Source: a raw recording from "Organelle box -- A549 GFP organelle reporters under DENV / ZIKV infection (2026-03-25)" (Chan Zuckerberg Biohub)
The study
Live A549 human lung adenocarcinoma cells, each well carrying one GFP-tagged organelle marker (NPM1, H2BC21, ACTB, SLC3A2 or G3BP1), were imaged in 3D every 6 h on a spinning-disk confocal, in two uninfected wells, one Dengue-infected well and one Zika-infected well per marker.

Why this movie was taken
It is one field of uninfected control well A5, for comparison with infected wells filmed with the same marker, layout and fixed contrast. Nobody chose it for what it shows, and it may be uneventful. Left panel: GFP-tagged G3BP1, used as a stress-granule marker, as a maximum projection that may not span the whole cell depth, reduced in size, gamma 0.7; the brightest parts can saturate. Right panel: same field, label-free phase reconstructed from brightfield, one plane. No channel reports infection; no virus was added here. 0.353 µm per pixel. Only 4 frames, at 0, 6, 12 and 18 h after the first; cells can move, divide or detach unseen between them. Bleaching, drift and focus are uncorrected.

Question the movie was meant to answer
Without virus, how is G3BP1-GFP distributed in the cells, and do its distribution, the cells' shape or their number change over 18 h?

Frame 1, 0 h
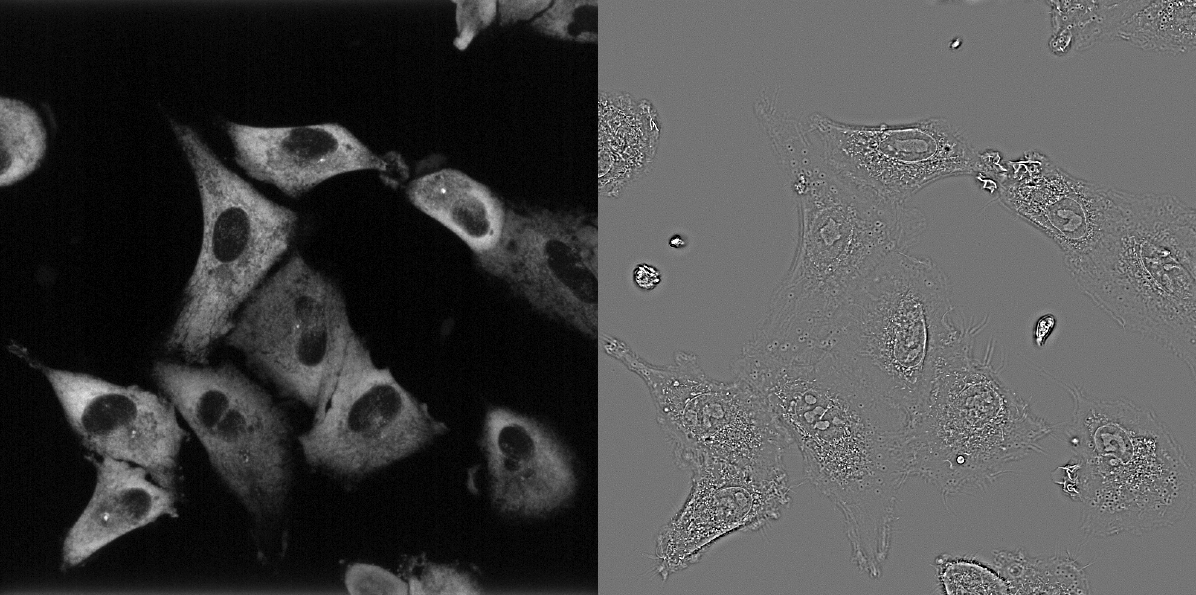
These A549 lung adenocarcinoma cells carry G3BP1-GFP, a tag on an RNA-binding protein that nucleates stress granules. In other work, G3BP1 stays dispersed in the cytoplasm while ribosomes translate actively. When stress blocks initiation, often through eIF2α phosphorylation, mRNAs leave polysomes and G3BP1 crosslinks the exposed RNA into many cytoplasmic condensates. Flaviviruses such as Zika are known to interfere with this response [PMC6613768], so these uninfected cells supply the baseline: does G3BP1 stay dispersed over 18 h without virus?

At the start, the cells look largely unstressed by this marker. G3BP1 fills the cytoplasm out into the tapered extensions and is largely excluded from the nuclei. Small dark gaps in it probably mark organelles or vesicles. No cell shows the scattered granules of a full stress response, but several hold one or a few tiny bright foci, often beside the nucleus. These could be small condensates, aggregates or centrosome-associated protein; one frame cannot tell. G3BP1 level differs between neighbours, through expression or cell thickness.

About fifteen cells, including those cut by the field edge, grow sparsely and cover about a third of the field. Most are flat and spread, with nucleoli and granular perinuclear cytoplasm visible in phase. Fine fibres at some edges suggest recent retraction or movement. At least two cells have lobed or paired nuclei, and no cell is clearly in mitosis.

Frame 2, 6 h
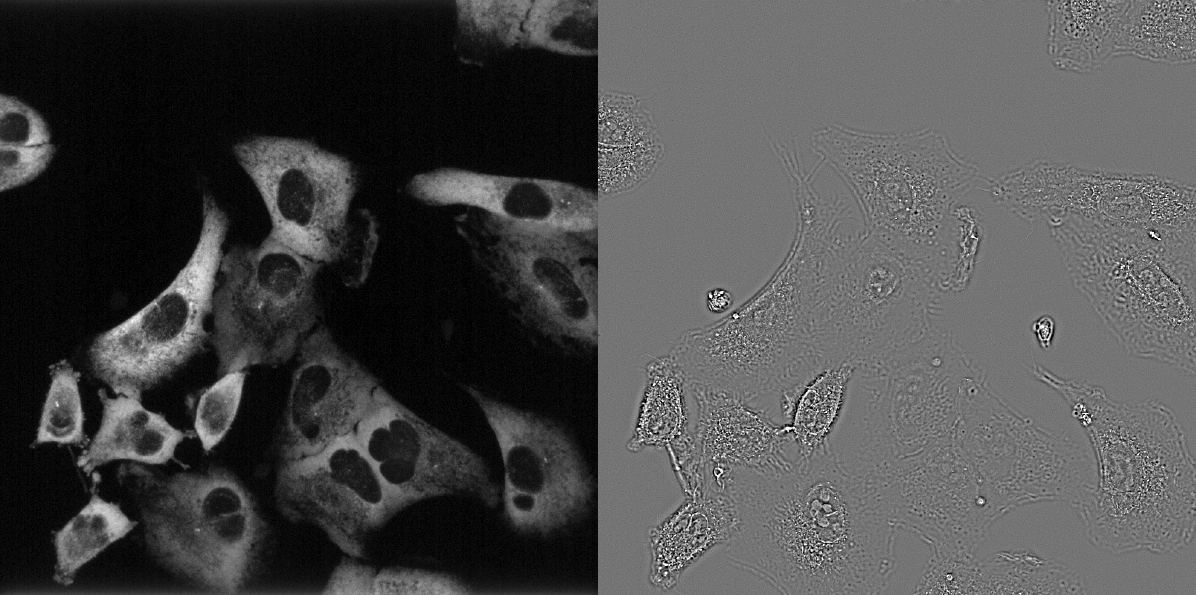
The population is moving and probably proliferating without a stress-granule response. Where two broad cells lay side by side at 0 h, four small, compact cells now sit close together, some joined by thin strands. Three of their nuclei measure only about 90–120 µm², against 200 µm² or more in most spread cells, so both broad cells probably divided between frames. A cell cut off by the field edge now shows two nuclei separated by a straight boundary, as recent daughters would, though the second could have been out of view before. In the central cluster, two large lobed nuclei lie side by side without a clear border between them. Both are as large as undivided nuclei nearby, so one binucleate cell or two pressed neighbours fits better than new daughters. The cell below the compact group already had paired nuclei at 0 h and keeps them, so that pair is not a division caught in progress. Mitosis itself fell between frames.

G3BP1 stays dispersed, with only rare foci, mostly near nuclei. The small cells look brighter, probably because they are thicker rather than because they make more G3BP1; projected cytoplasm would also explain their less distinct nuclei.

Other cells have crawled. The tall cell has probably bent into a crescent, with its nucleus about 35 µm from its former place. The upper cell appears to extend a thin, G3BP1-poor lamella with a ruffled rim, and the isolated cell trails a narrow tail, consistent with actin-driven crawling.

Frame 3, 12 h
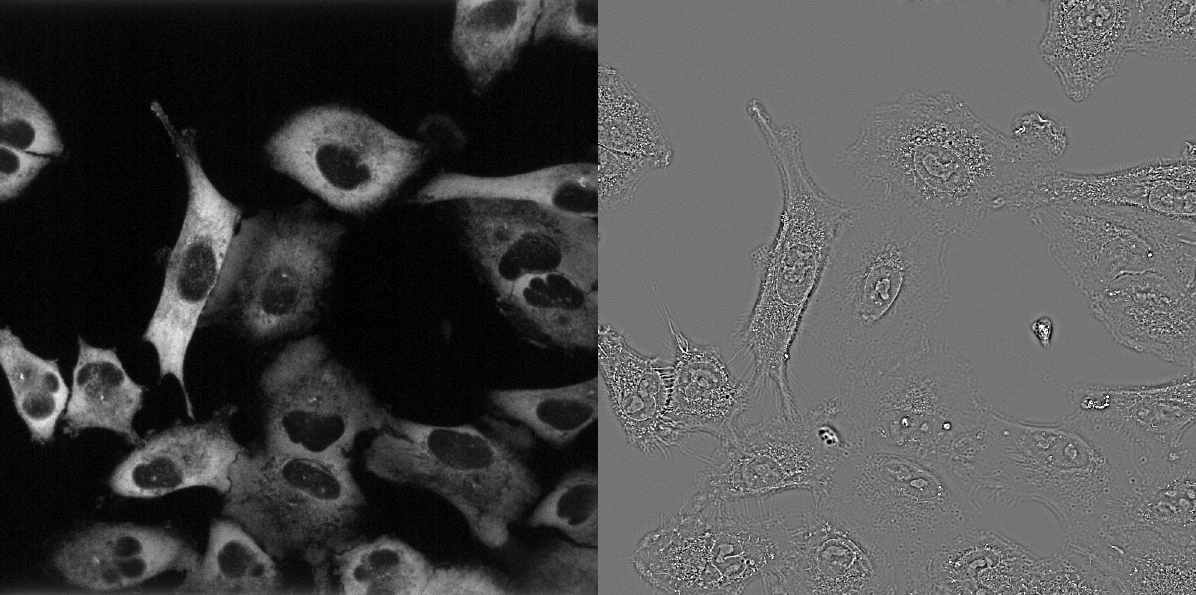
The uninfected cells keep crawling and respreading, and still no stress-granule response appears. G3BP1 remains dispersed in the cytoplasm. The few foci lie mostly beside or over nuclei, including a small cluster next to an indented nucleus in the central group. Pericentrosomal protein would fit that position, but small condensates remain possible.

The tall cell has narrowed into a spindle about 110 µm from end to end, with a long extension at one end and a forked, thinly drawn tail at the other. Its nucleus has moved away from the fork since 6 h, so this is probably polarised actin protrusion with incomplete release of rear adhesions. The upper cell has pulled away from its dim neighbour, its nucleus moving about 20 µm toward the side of its ruffled, G3BP1-poor lamella, consistent with directed migration.

Of the four small cells, two remain compact and touching. The spindle-shaped one probably became the broader cell nearby, as daughters do when they reattach. Where one dim nucleus lay at the far side, two lobed nuclei now sit close together. Each is about as large as the single one was (roughly 200–275 µm²), so a neighbour moving in is at least as likely as another division. More cells also occupy the lower field, through division, migration or both.

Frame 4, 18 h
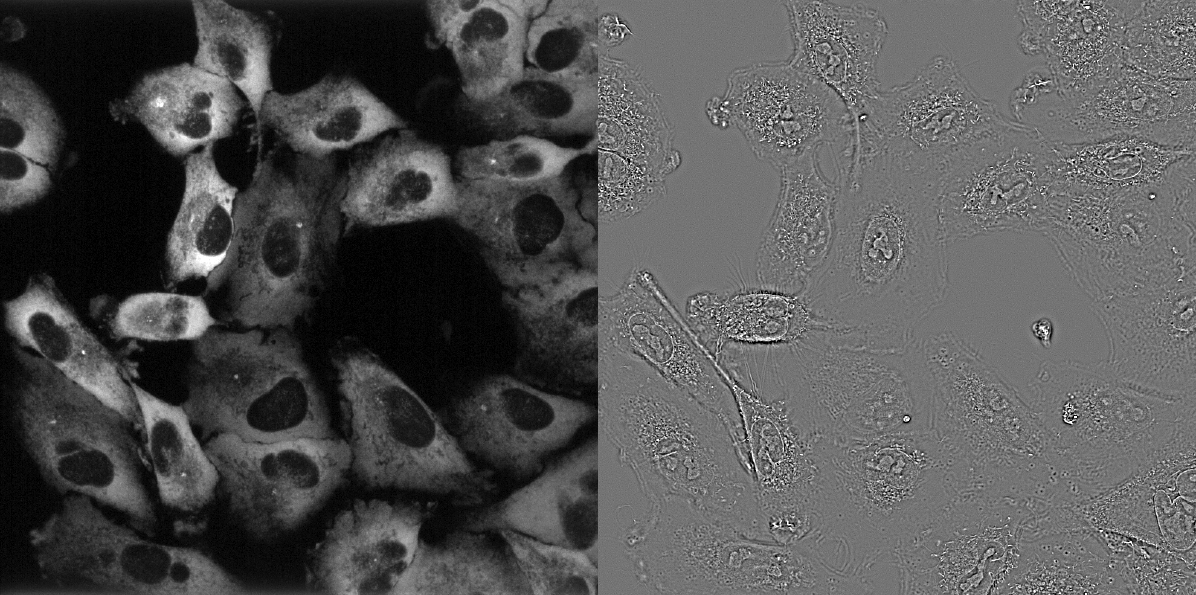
Without virus, the population keeps filling the field and rearranging with no field-wide stress-granule response through 18 h. G3BP1 stays diffuse and largely outside nuclei, as expected if translation continues. Most foci remain single and close to nuclei. The dim central cell has had one or two beside or over its nucleus at 6, 12 and 18 h, which favours a stable pericentrosomal structure or aggregate, although a dissolved and re-formed condensate would look the same. One newly seen cell, with a lobed nucleus, holds a larger cluster to one side of that nucleus, in granular cytoplasm; being confined to one spot, it looks more like an aggregate or trapped protein than scattered stress granules.

The spindle cell has probably shortened from about 110 to 50 µm, losing both its long extension and its forked tail. Releasing adhesions at the tail alone would not explain that; it seems to have retracted at both ends. Two cells now lie where the upper cell was, with nuclei of about 130–175 µm² against nearly 240 µm² before, which favours division over arrival of a neighbour. Of the compact pair, at least one probably respread into an elongated cell, while a compact cell bordered by fine fibres now sits nearby. About 28 cells are visible, counting those at the edge, nearly double the start. Cells cover over 60% of the field, up from about 43% at 12 h. Some entered at the upper margin, where the field was empty at 12 h, so division is not the only source.

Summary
G3BP1 is an RNA-binding protein that, in other work, stays dispersed while ribosomes translate and condenses with untranslating mRNAs into stress granules when initiation is blocked [PMC10830107]. In these uninfected A549 cells it remained mainly diffuse in the cytoplasm and low in nuclei at 0, 6, 12 and 18 h, with only a few foci, mostly near nuclei, and an unchanged average level per cell area. That suggests no sustained stress-granule response, although translation itself was not measured.

Meanwhile the cells moved and probably proliferated. By 6 h, four compact cells with small nuclei lay where two broad ones had been, so divisions probably occurred unseen. By 12 h one cell had become a long spindle with a forked tail, and some compact cells had probably respread. By 18 h the spindle had probably retracted at both ends to less than half its length, two cells with smaller nuclei lay where the upper cell had been, and cells covered about 62% of the field, up from 32% at the start. Their number nearly doubled from 0 to 18 h through division and entry from outside.

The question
Largely answered for this field at the four sampled times. Without virus, G3BP1-GFP is diffuse in the cytoplasm, largely excluded from nuclei, with sparse foci mostly near nuclei. All four frames show this, and the overall pattern does not change; the exception is a larger cluster beside the nucleus of one cell at 18 h. The absence of granules is meaningful, because the same marker and contrast do show them: in one Dengue and one Zika field, many cells carried scattered bright granules by 12–18 h, while no cell here held such a group and two other uninfected fields looked similar. Those infected-well granules need not all be stress granules, since wild-type A549 cells can also form G3BP1-containing RNase L bodies [PMC10830107].

Cell shape does change, through compact cells at 6 h, the spindle at 12 h and its shortening by 18 h. Cell number rises from about 15 to about 28, counting cells cut by the edge. The 6 h gaps could hide transient granules and prevent reliable lineages, a limited projection could miss foci, and a few fields cannot represent all uninfected cells.

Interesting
First, small G3BP1 foci sit near nuclei without added stress, including in the dim central cell at 6, 12 and 18 h. They could be pericentrosomal protein, aggregates or tiny condensates; I am unsure which. Co-staining for pericentrin, PABP and poly(A) RNA would help, with FRAP and cycloheximide, which in other work dissolves true stress granules by holding mRNA on ribosomes. 1,6-hexanediol is less clean, as it impairs kinases and phosphatases directly [PMC7948595].

Second, several nuclei are lobed or paired, and some cells show a small G3BP1-free satellite body beside the main nucleus (6, 12 and 18 h). One pair persisted from 0 to 6 h, and other uninfected fields show such nuclei too, so this looks like a standing trait rather than fresh division. Chromosome missegregation or failed cytokinesis, common in cancer lines, could cause it; the shapes are clear, the cause uncertain, and a satellite could also be a vacuole. H2B imaging every few minutes with a membrane marker would show it.

Third, neighbours differ in G3BP1 brightness, and broad, flat cells are often dimmer. Thickness probably explains some of this, but expression may differ too, and in other work G3BP1 overexpression alone can drive stress-granule assembly [PMC13036192]. Volume-normalised 3D intensity, followed by arsenite, would test whether bright cells form granules sooner.

